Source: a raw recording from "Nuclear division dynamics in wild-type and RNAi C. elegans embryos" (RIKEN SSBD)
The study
A collection of 3D time-lapse DIC recordings of early C. elegans embryos, either wild type or with one gene silenced by RNAi, made to measure nuclear division dynamics.

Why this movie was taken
It is one recording of many, not chosen for what it shows, and it may be uneventful. One embryo is filmed after RNAi of R10E11.8. Imaging is label-free DIC: there is no fluorescent marker, and grey levels show optical relief, not the amount of any molecule. The six panels (three across, two down) are six focal planes of the same embryo, 3.5 µm apart, in reading order, so a nucleus can pass from one panel to the next. There are 180 frames, 40 s apart, from 0 to 119.3 min; time since fertilisation is not recorded. Scale is 0.158 µm per pixel, probably for the full 1200 by 800 file. Anterior is not marked. Each frame was shrunk and divided by its median brightness, so overall brightness changes cannot be interpreted. 28 missing frames are black, and events between planes may be missed. Wild-type (N2) recordings in the same collection serve for comparison.

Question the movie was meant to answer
When and where do nuclei divide in an embryo with R10E11.8 silenced, and does this differ from wild type?

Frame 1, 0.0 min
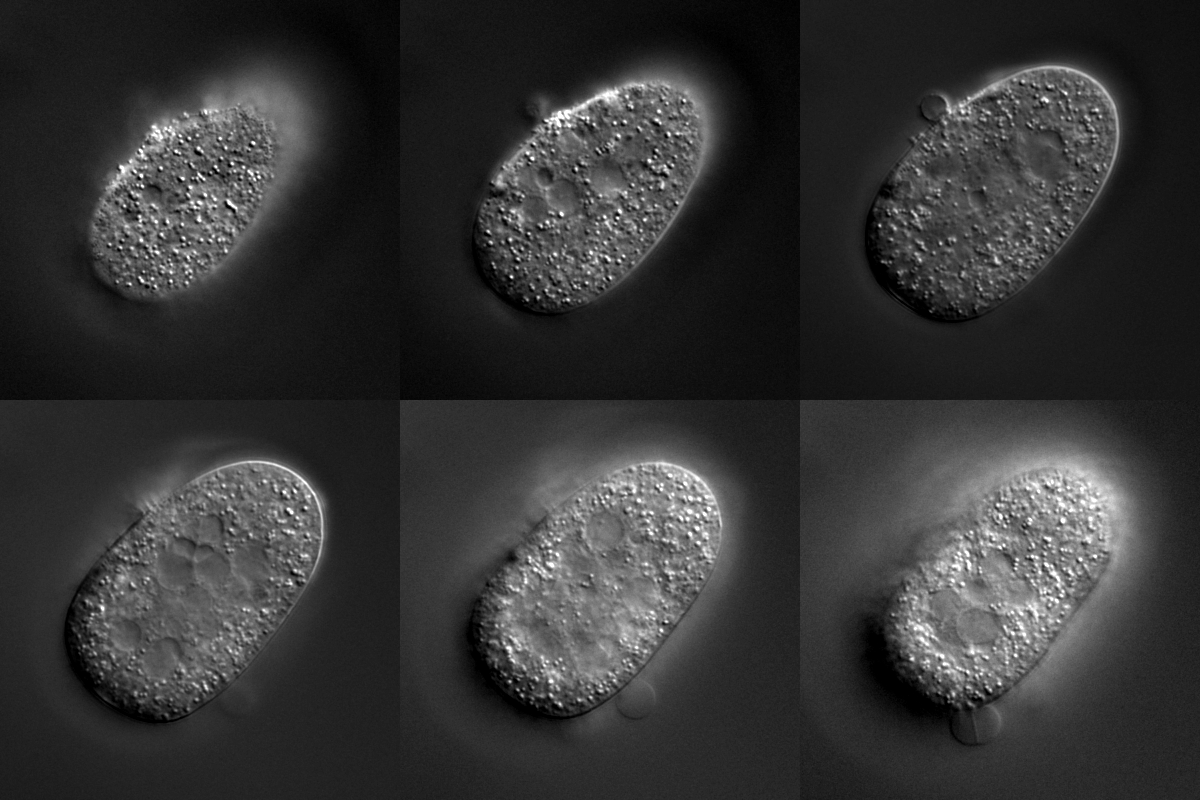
A C. elegans embryo normally divides by a fixed, asymmetric programme. Centrosomes build a spindle in each cell, the nuclear envelope breaks down, chromosomes separate, and a cortical actomyosin furrow splits the cytoplasm so that each cell keeps one nucleus. In DIC, nuclei show as smooth discs because they exclude the yolk and lipid granules that roughen the cytoplasm. R10E11.8 is vha-1, which encodes a proton-channel subunit of the V-ATPase that acidifies endosomes and lysosomes. Silencing it could disturb membrane traffic, osmotic balance or eggshell formation, and so cytokinesis. The recording asks whether nuclear divisions keep their timing and place.

The embryo already holds many rounded, granule-free compartments spread through several planes. Convincing cell boundaries are missing: compartments about 4 to 6 µm wide crowd together near the middle, and granular cytoplasm seems to run continuously around them. In wild-type embryos of this collection, by contrast, membranes between early cells are plain. Nuclei may have multiplied without completed cytokinesis: embryos depleted of VHA-19, a predicted V-ATPase accessory protein, hold several nuclei in uncellularised cytoplasm and tend to swell until they fill the eggshell (PMC3388054). This embryo too lies close against its shell. Like living wild-type nuclei, most discs look more watery than the cytoplasm, but so would vacuoles, and a single frame cannot separate them. Clear spherical blebs several micrometres wide sit outside the embryo, probably membrane or cytoplasm escaping through a weak shell. No division can be judged from one frame.

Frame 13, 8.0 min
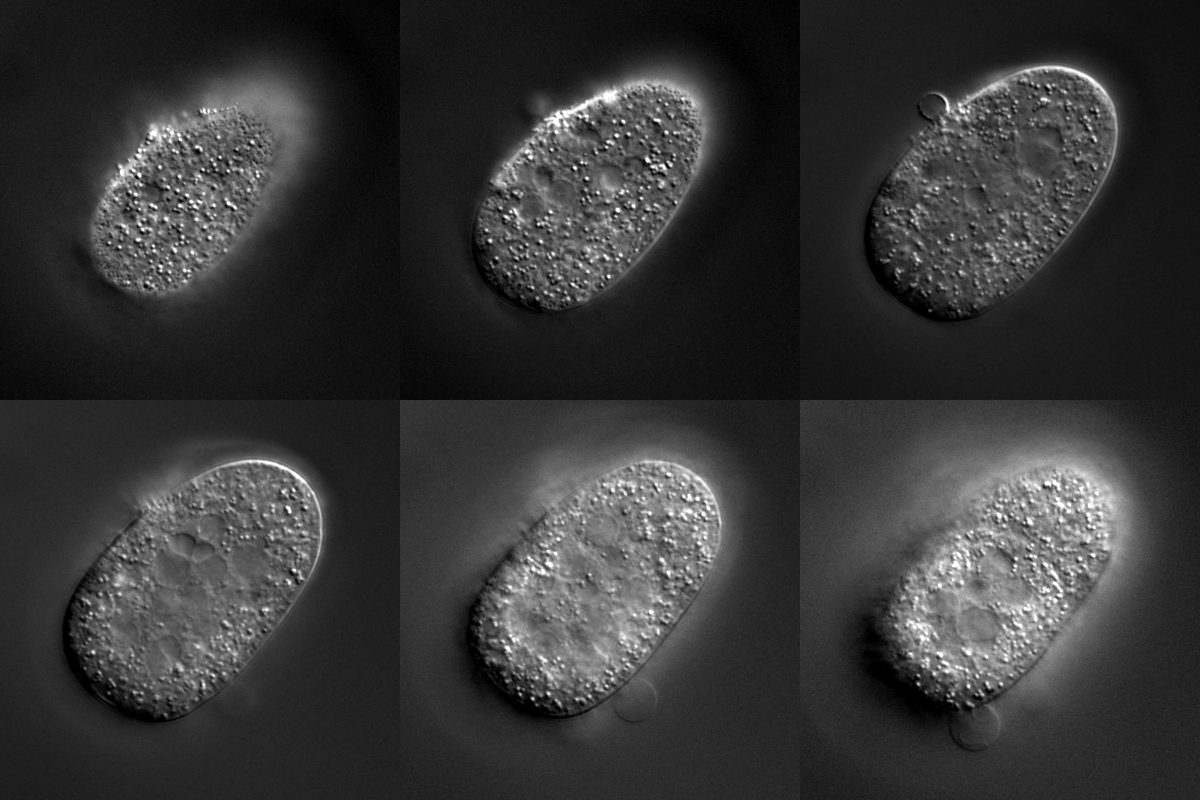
The embryo is already abnormally still and completes no nuclear division in these eight minutes. Its granules creep by only a fraction of a micrometre and keep most of their pattern over 2 min, whereas in wild-type embryos of this collection motors and cortical flows largely rearrange the pattern in that time. So internal transport is probably failing from the start, before any cell-cycle delay could be judged. No spindle-shaped clearing, daughter pair or furrow appears.

The discs keep their places but their contents begin to change. A disc near one end loses its relief by 8 min while the granules around it stay sharp, so its contents have come to match the cytoplasm in density. Focus drift would blur its neighbours too. Envelope breakdown could also erase a nucleus, but granules do not invade the space and its outline can still be traced. In the central cluster, two small watery compartments enlarge against two larger, paler ones. Water and solutes are probably redistributing across membranes that no longer control them.

Outside the embryo, the partition in one bleb bows from a straight wall at 0 min into a rounded outline by 6.7 min. The inner membrane persists, so its two compartments are changing shape, not fusing.

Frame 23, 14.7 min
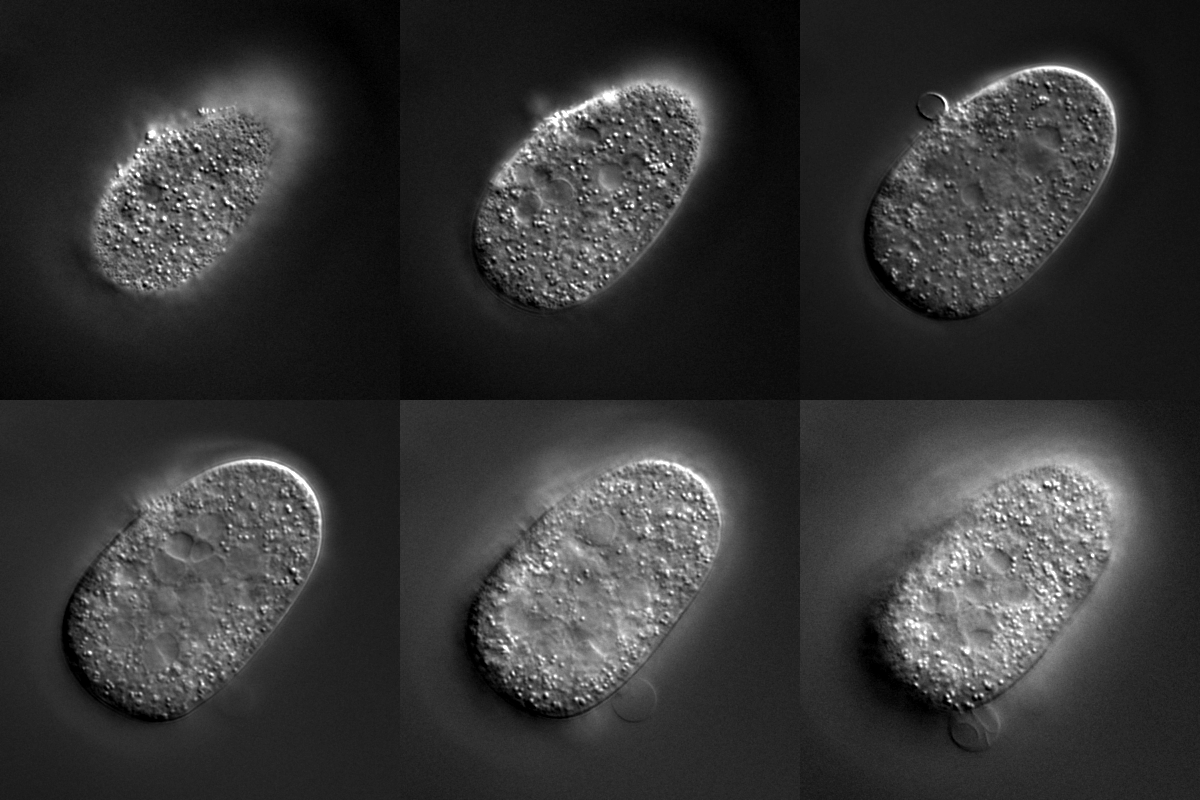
The embryo's compartments remodel further, and nothing in this resembles mitosis. In the last focal plane, the large smooth disc keeps its outline until about 10 min, then turns angular and gives way to a smaller compartment beside pale curved walls that run between the granules. Those walls are probably membranes shared by neighbouring compartments. Nuclear envelope breakdown could also erase a disc, but wild-type nuclei in this collection then make a spindle and a daughter pair within minutes, and here neither forms.

The same change occurs elsewhere, which points to a process acting across the embryo. In the central cluster, the two small watery compartments keep swelling and press on the two paler ones; all four are still present at 14.7 min. The disc near one end that had lost its relief now regains a faint outline with the relief reversed, as if its contents have become denser than the cytoplasm. Watery compartments that gain fluid while others lose it would produce both changes, perhaps because ion pumping is failing, though no ion or energy level is reported here.

Granule movement falls further. The large outer bleb divides into several rounded inner compartments that change shape between frames, so its thin membranes stay mobile while the embryo's interior slows.

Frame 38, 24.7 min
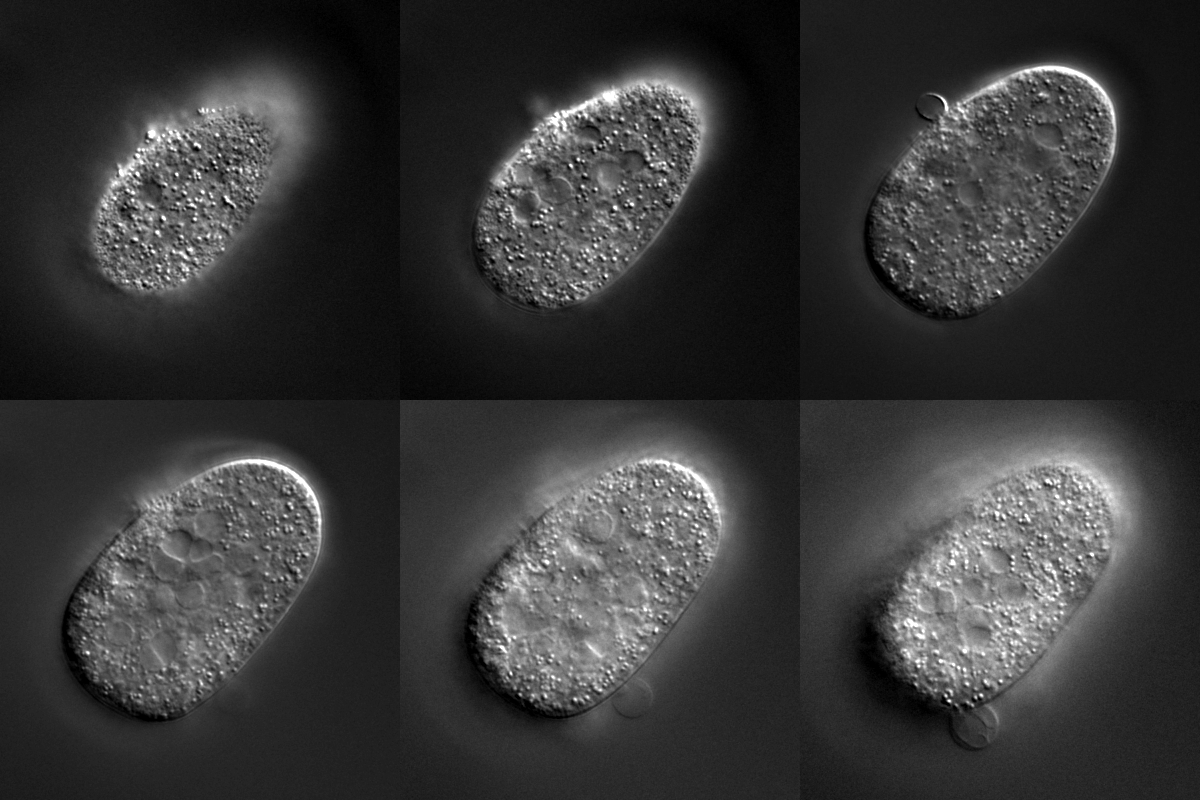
The embryo's smooth compartments now sort into two kinds, one condensing and one swelling. Several discs show reversed relief, meaning that their contents have become optically denser than the surrounding cytoplasm, and at least two have shrunk since the start, one from about 6 to 5 µm. This is why more discs look distinct. Wild-type nuclei in this collection look more watery than the cytoplasm, so these discs do not look like nuclei re-forming after mitosis. They could be nuclei losing water while their chromatin condenses: ATP depletion compacts chromatin in human cells (PMC3694102), and anoxia condenses interphase chromatin in C. elegans embryos (PMC1343549). Without a chromatin marker that remains a guess.

The other compartments keep the watery relief and enlarge. In the central cluster one has grown from about 3.5 to more than 5 µm across since the start. Where a watery compartment presses on a denser neighbour, their shared boundary sharpens into a bright wall. The thin straight partition in the plane next to last is probably such a wall cut edge-on, because it lies beside a watery compartment in the plane before it. No nucleus breaks down, no daughter pair appears and no furrow advances. Granules creep less and less, so the remodelling runs on in a cytoplasm that is losing mobility.

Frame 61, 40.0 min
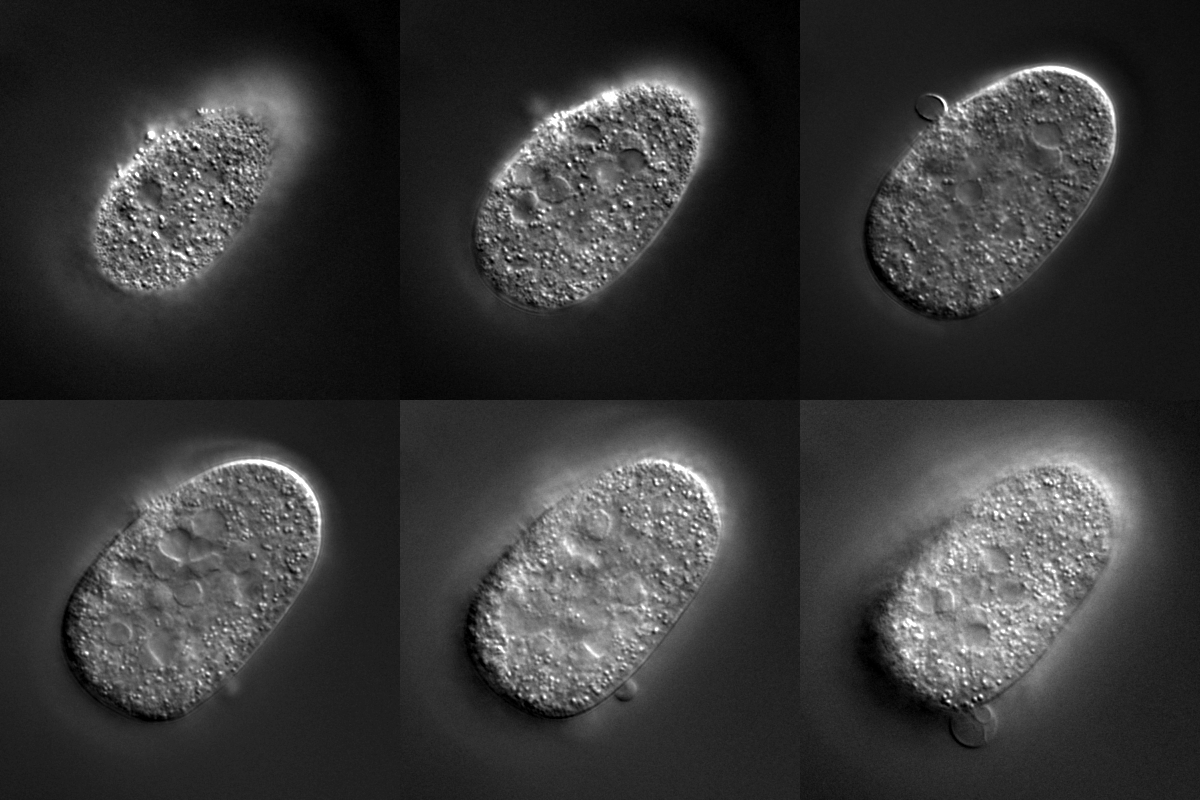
The embryo's remodelling slows towards a standstill, and it shows no mitosis over these 15 minutes. Most discs keep their places, and no spindle clearing, daughter pair or furrow appears. Granules now keep almost the same pattern for many minutes, so the cytoplasm lacks the vigorous flows that usually accompany division. In a wild-type recording of this collection, nuclei of the two-cell stage break down, divide and break down again within about 15 minutes.

The two kinds of compartment go on diverging, though more slowly. One watery compartment near an end enlarges, and the watery members of the central cluster press their walls into a broader, curved boundary. The condensed discs gain relief and shrink a little, one to about 4 µm. Fluid shifting between compartments would explain both without any cell cycle, and disturbed membrane traffic after V-ATPase loss could contribute.

Outside, one bleb shrinks from about 6 to little more than 3 µm, mostly between 28 and 37 min. Its edge grows sharper as it shrinks, so it is losing water and concentrating its contents, not drifting out of focus. The medium may therefore be drawing water from it once its membrane no longer holds solutes in balance, although part of it could also be retracting.

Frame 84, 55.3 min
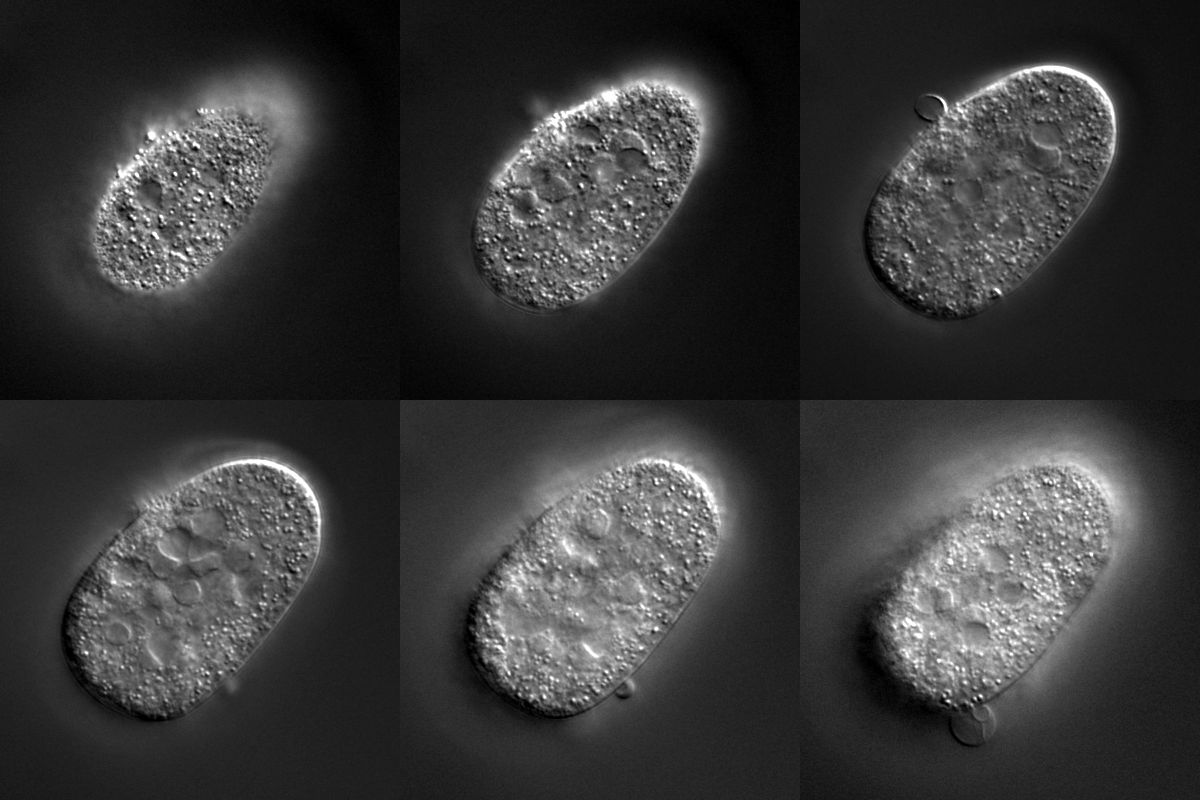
The embryo has come almost to a stop and is perhaps dying. Over these 15 minutes the discs keep their number and place in every plane, and no spindle clearing, daughter pair or furrow appears. Many individual granules hold the same positions relative to their neighbours. The missing frames leave gaps of no more than about three minutes, and the layout matches on both sides of each, so a division hidden there is unlikely. A living embryo's motors and cortical flows normally keep its granules jostling, so this stillness suggests that transport has largely stopped, probably through energy loss or stiffening of the cytoplasm.

Only slow relaxation continues. The curved partition in the central cluster shifts slightly, the condensed discs gain a little more relief, and the shrunken outer bleb loses a further half micrometre. These changes decline with time and need no cell cycle; they look like fluid and membranes settling towards equilibrium. The decline has been gradual since the recording began, without an abrupt halt, which fits a progressive failure better than a single sudden injury during filming. One embryo cannot show that losing VHA-1 caused it, since damage during mounting could look the same.

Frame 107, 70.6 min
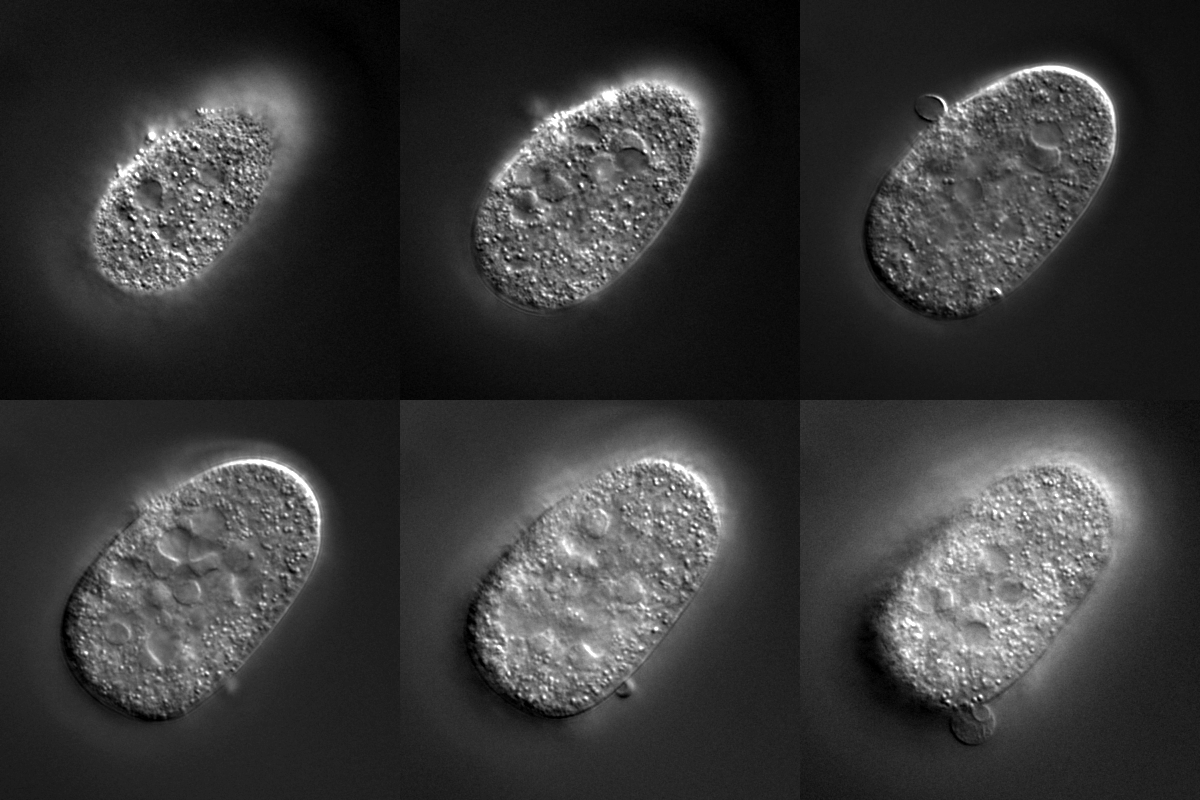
The embryo stays arrested: its discs, the partitions between them and many individual granules keep their places in every plane, and no division or furrow appears. The compartments stay distinct and the embryo keeps its outline, so it has not burst or broken down internally. Intact membranes do not prove that it is alive, however, because membranes in a stiffened, dead cytoplasm could hold their shapes for a while.

The main change is outside. The large outer bleb, smooth inside until now, begins to turn mottled, first in a small side compartment at about 65 min and then throughout its main compartment by 70.6 min. Its outline and inner walls persist, so it is not bursting. Its contents are probably clumping or breaking into small vesicles, as released cytoplasm might do when nothing maintains its proteins and membranes.

No division has been seen for more than 70 minutes, too long for an ordinary interphase at this stage. C. elegans embryos deprived of oxygen also arrest their cell cycles and resume when oxygen returns (PMC1343549). A reversible energy shortage therefore remains possible beside death, and only renewed granule movement or division would separate the two.

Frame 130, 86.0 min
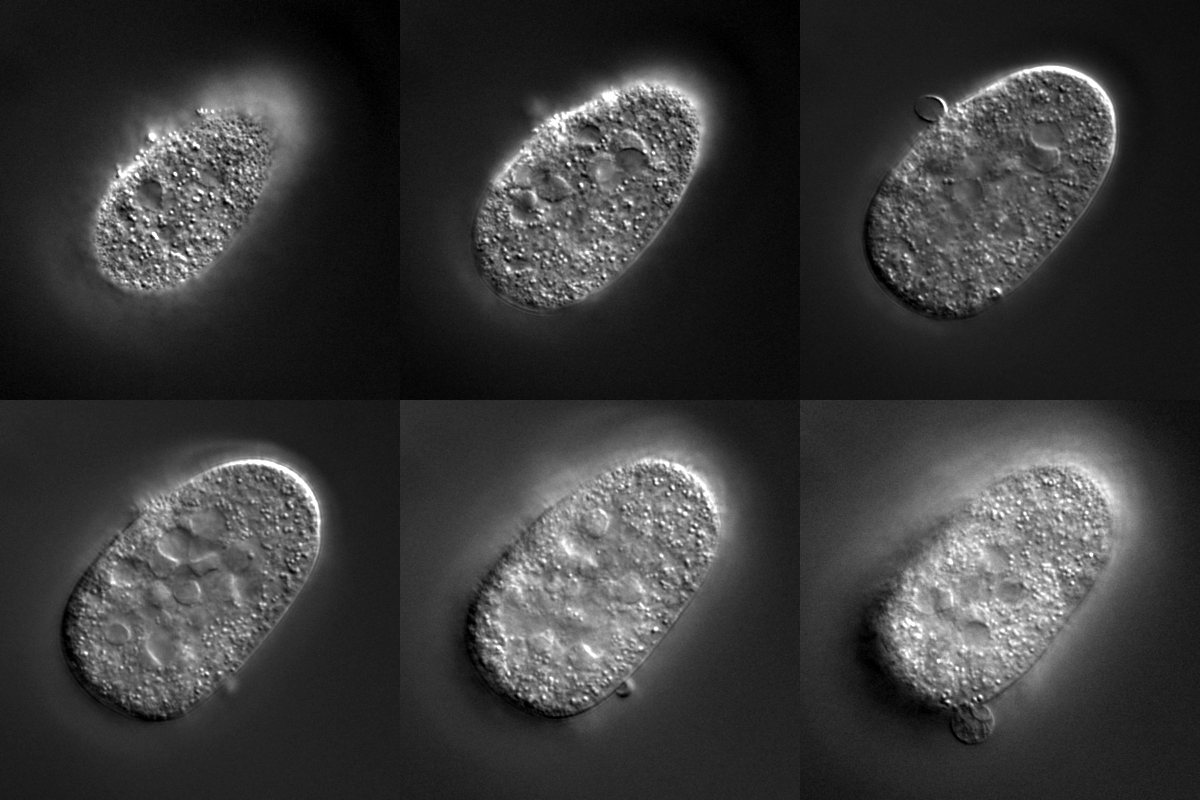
The embryo remains arrested, with no sign of restarting. The discs, their partitions and the pattern of individual granules hold in every plane, and no nucleus disappears, divides or gains a furrow beside it. Granules in fluid cytoplasm would drift at least a little by diffusion even without motors, so the fixed pattern suggests that the cytoplasm has set into a stiff, crowded gel. Energy depletion does this in yeast, where particles lose most of their mobility as the cytoplasm acidifies (PMC4850707). The same stillness would follow death, and nothing here separates them.

The clearest change is outside, where the contents of the large bleb go on coarsening: the mottling that began in the previous interval deepens into distinct lumps. As the lumps grow they also move less from frame to frame, so the bleb's contents seem to be clumping and then locking in place, as the embryo's own cytoplasm has already done. This needs no living activity. With no division to time, this embryo cannot show how losing VHA-1 affects the rhythm of nuclear division.

